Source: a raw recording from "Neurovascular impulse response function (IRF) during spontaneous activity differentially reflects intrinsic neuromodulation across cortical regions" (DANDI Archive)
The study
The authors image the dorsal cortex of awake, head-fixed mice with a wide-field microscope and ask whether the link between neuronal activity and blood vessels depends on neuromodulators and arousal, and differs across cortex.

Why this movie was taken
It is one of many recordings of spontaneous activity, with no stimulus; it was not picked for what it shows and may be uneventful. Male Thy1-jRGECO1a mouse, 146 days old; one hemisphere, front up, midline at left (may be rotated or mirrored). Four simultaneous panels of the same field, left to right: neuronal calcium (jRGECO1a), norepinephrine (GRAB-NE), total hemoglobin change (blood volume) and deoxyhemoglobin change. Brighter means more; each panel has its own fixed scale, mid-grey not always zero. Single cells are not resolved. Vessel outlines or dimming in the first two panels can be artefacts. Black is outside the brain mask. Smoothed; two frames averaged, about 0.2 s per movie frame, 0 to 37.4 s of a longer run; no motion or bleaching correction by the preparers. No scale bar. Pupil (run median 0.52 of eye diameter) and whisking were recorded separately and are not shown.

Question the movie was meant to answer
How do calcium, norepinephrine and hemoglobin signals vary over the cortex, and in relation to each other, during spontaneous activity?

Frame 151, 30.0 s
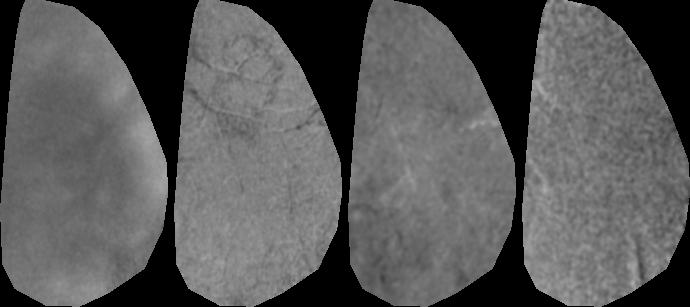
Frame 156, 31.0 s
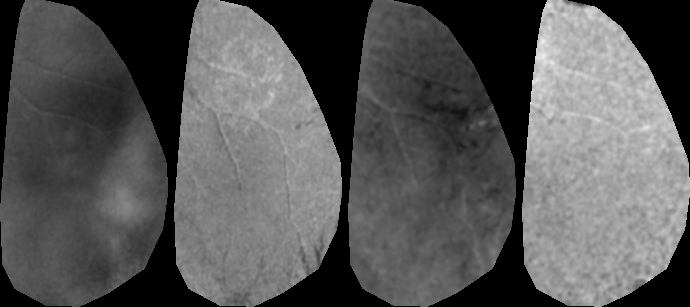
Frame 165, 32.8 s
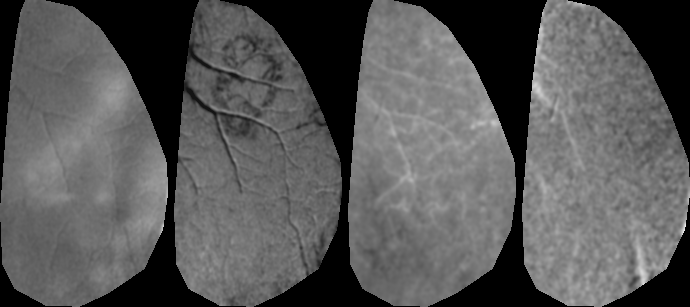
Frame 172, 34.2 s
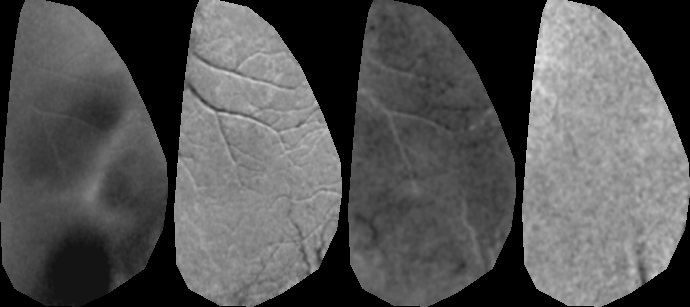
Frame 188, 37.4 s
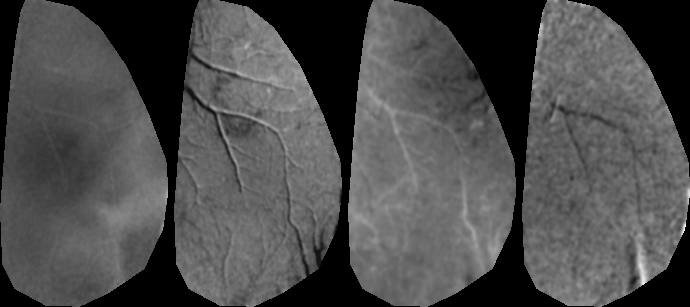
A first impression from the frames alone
A narrow Y-shaped ridge of activity runs between quiet territories, possibly along area borders. Seen: at 34.0-34.2 s calcium stays high only in a thin oblique arc that forks at its posterior end, with a faint branch running medially. Quiet anterolateral, lateral and posterior territories lie on its sides. Foci at 10.6, 16.0, 23.4, 26.6 and 32.0 s fall near the same oblique line, and small foci near the medial vein's tip at 12.8 and 32.8-33.0 s lie near the medial limb. Inference: a strip between primary sensory areas, such as association or higher visual cortex, stays active while primary areas pause, giving a negative image of the primary map. A wavefront passing at that moment, or a residue left by neighbouring troughs, is the alternative. The fixed position over two frames and its partial recurrence favour anatomy.

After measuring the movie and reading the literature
Brief active strip between quiet sensory cortex territories
For under a second, a thin Y-shaped strip of mouse cortex became active while territories around it went quiet; nearly the same shape appeared once more 11 seconds earlier, but it was not a standing feature of quiet periods, and whether it follows a border between brain areas is untested.

Two needed tests could not be run, and two came out against a general claim. There is no atlas registration or scale, so area names are guesses from layout, and 0.2 s averages cannot show fast motion. Averages over quiet frames contain no clear ridge along the long limb in either movie of this mouse, and a search for recurring lines, leaving the event out, does not select it: 1 event here, 0 in the sibling movie, against 12 for a more anterior streak. The first reader's idea that a strip stays active whenever primary areas pause is therefore too general.

What is seen is a real event. In an awake, unstimulated mouse, calcium fell over much of the dorsal cortex at about 33.4 s. Within this quiet spell a thin oblique strip lit up for about 0.8 s, with short forks at its posterior end. It stands 2.3-3.1 % dF/F above its higher flank, is about 20 px wide, and its average crest moves by no more than 1 px over frames 170-173. It is not merely what was left when neighbours dimmed: between frames 168 and 171 the strip rose by about 2.6 % while territories around it fell. It follows no vessel and persists in frames with negligible image shift. The posterior disc is clipped at the display floor.

Nearly the same Y appeared eleven seconds earlier, at frames 114-115: two events in one of two movies of this mouse. The match is close posteriorly and off by 9-16 px anteriorly. A third, partial version at frame 159 lies 6-9 px medial. The strip runs parallel to the sharpest change in functional correlation, measured without the event and again in the sibling movie, yet over most of both movies it simply follows the medial module (r=0.97). By eye, strips between dark territories occur in 2 of 4 movies from two other mice. Only the posterolateral cortex at the fork is relatively bright in quiet-frame averages of both movies.

The best explanation is occasional activation along a border zone, possibly dysgranular S1 with parietal cortex; the main rival is a wave pausing there. Blood volume does not decide. The nearest opened paper reports a dysgranular strip of about 0.4 mm driven by noxious heat beside a suppressed barrel field (PMC9243138). What is left as new is a spontaneous version of unproven identity. Two central papers on spontaneous motifs were not open and the source paper was not found.

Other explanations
1. Travelling wavefront or edge of a lateral wave: about 0.3. For: frame 167 crest +6 px, frame 174 -6 px overall and up to -20 px by quarter, lateral activity by 175-177; in 115-116 the ridge joins a bright lateral rim; line position is not preferred. Against: crest does not advance over 170-173. Faster motion untested.
2. Residue between independent troughs: about 0.2. For: its shape is outlined by dark territories. Against: the ridge rises by about 2.6 % while the flanks fall.
3. Vessel, motion or hemodynamic artefact: about 0.05. For: estimated shifts of -4.2, -1.5 and -1.75 px at frames 168, 169, 171 (reliability uncertain, vessel contrast flips); high-pass calcium correlates 0.47 with the NE panel and 0.43 with HbT in the region. Against: shift near zero at 170, 172, 173 with the ridge equally strong; it is not on a vessel; HbT then is about -0.6 uM on both ridge and medial flank.
4. Higher visual cortex alone: plausible for the fork, unlikely for the long limb, which lies far anterior of the posterior disc (inference).
Processing: spatial smoothing and two-frame averaging can widen or blur a ridge and hide motion, but are uniform and would not make an oblique strip; display clipping affects the disc and not the ridge. Excerpting matters more: 37 s of a 10-minute run cannot give a rate. Scattered light and out-of-focus layers are summed, so width is an upper bound.

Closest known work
Nearest opened: PMC9243138 (passages). Mouse S1 dysgranular region is a strip of about 0.4 mm beside the barrel field and near the paw region; noxious heat drives it and suppresses barrel L2/3. Same: narrow strip active beside a suppressed field. Differs: evoked by pain, mainly electrodes. Left as new: a spontaneous, stimulus-free Y seen across a hemisphere, in 2 events, with identity unproven.
PMC10097678 (passages): wide-field forelimb proprioception; mentions the dysgranular zone between forelimb and orofacial S1 as a hypothesised area 3a homologue. Passive movement, no spontaneous strip.
PMC12436497 (passages): RL lies between V1 and S1 with inputs from both; candidate for the fork. Topography and development, no transient ridge.
PMC5328594 (abstract only; not opened): spontaneous mesoscale motifs in awake and anaesthetised mice. Same kind of event; this pattern not checked.
PMC6596702 and PMC3928052 (cited in PMC11177117): tried, not in the open collection; a prior picture cannot be excluded.

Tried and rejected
Low-activity and all-three-territories-low averages: no clear ridge on the long limb.
Template matching against shifted, rotated and reflected templates: the true template ranks in the top 0.2-2.1% of transforms in both movies, but transforms are not independent and the template comes from the event; a lead only.
Line search leaving the event out: does not pick this ridge; it needs a ridge along 75% of a 60 px line at 0.35 SD depth, and finds other oblique streaks, so it can detect lines. Its strict rule also credits only 1 event at this line here, so it may miss faint ones.
Partial correlation of the ridge ROI after removing flanks: a local patch, weak links to front (0.14, 0.05) and lateral rim (0.16, 0.21); no network claim.
A check stopped on an array-length error; redone as a check.
Optical flow at full rate and atlas registration could not be run.

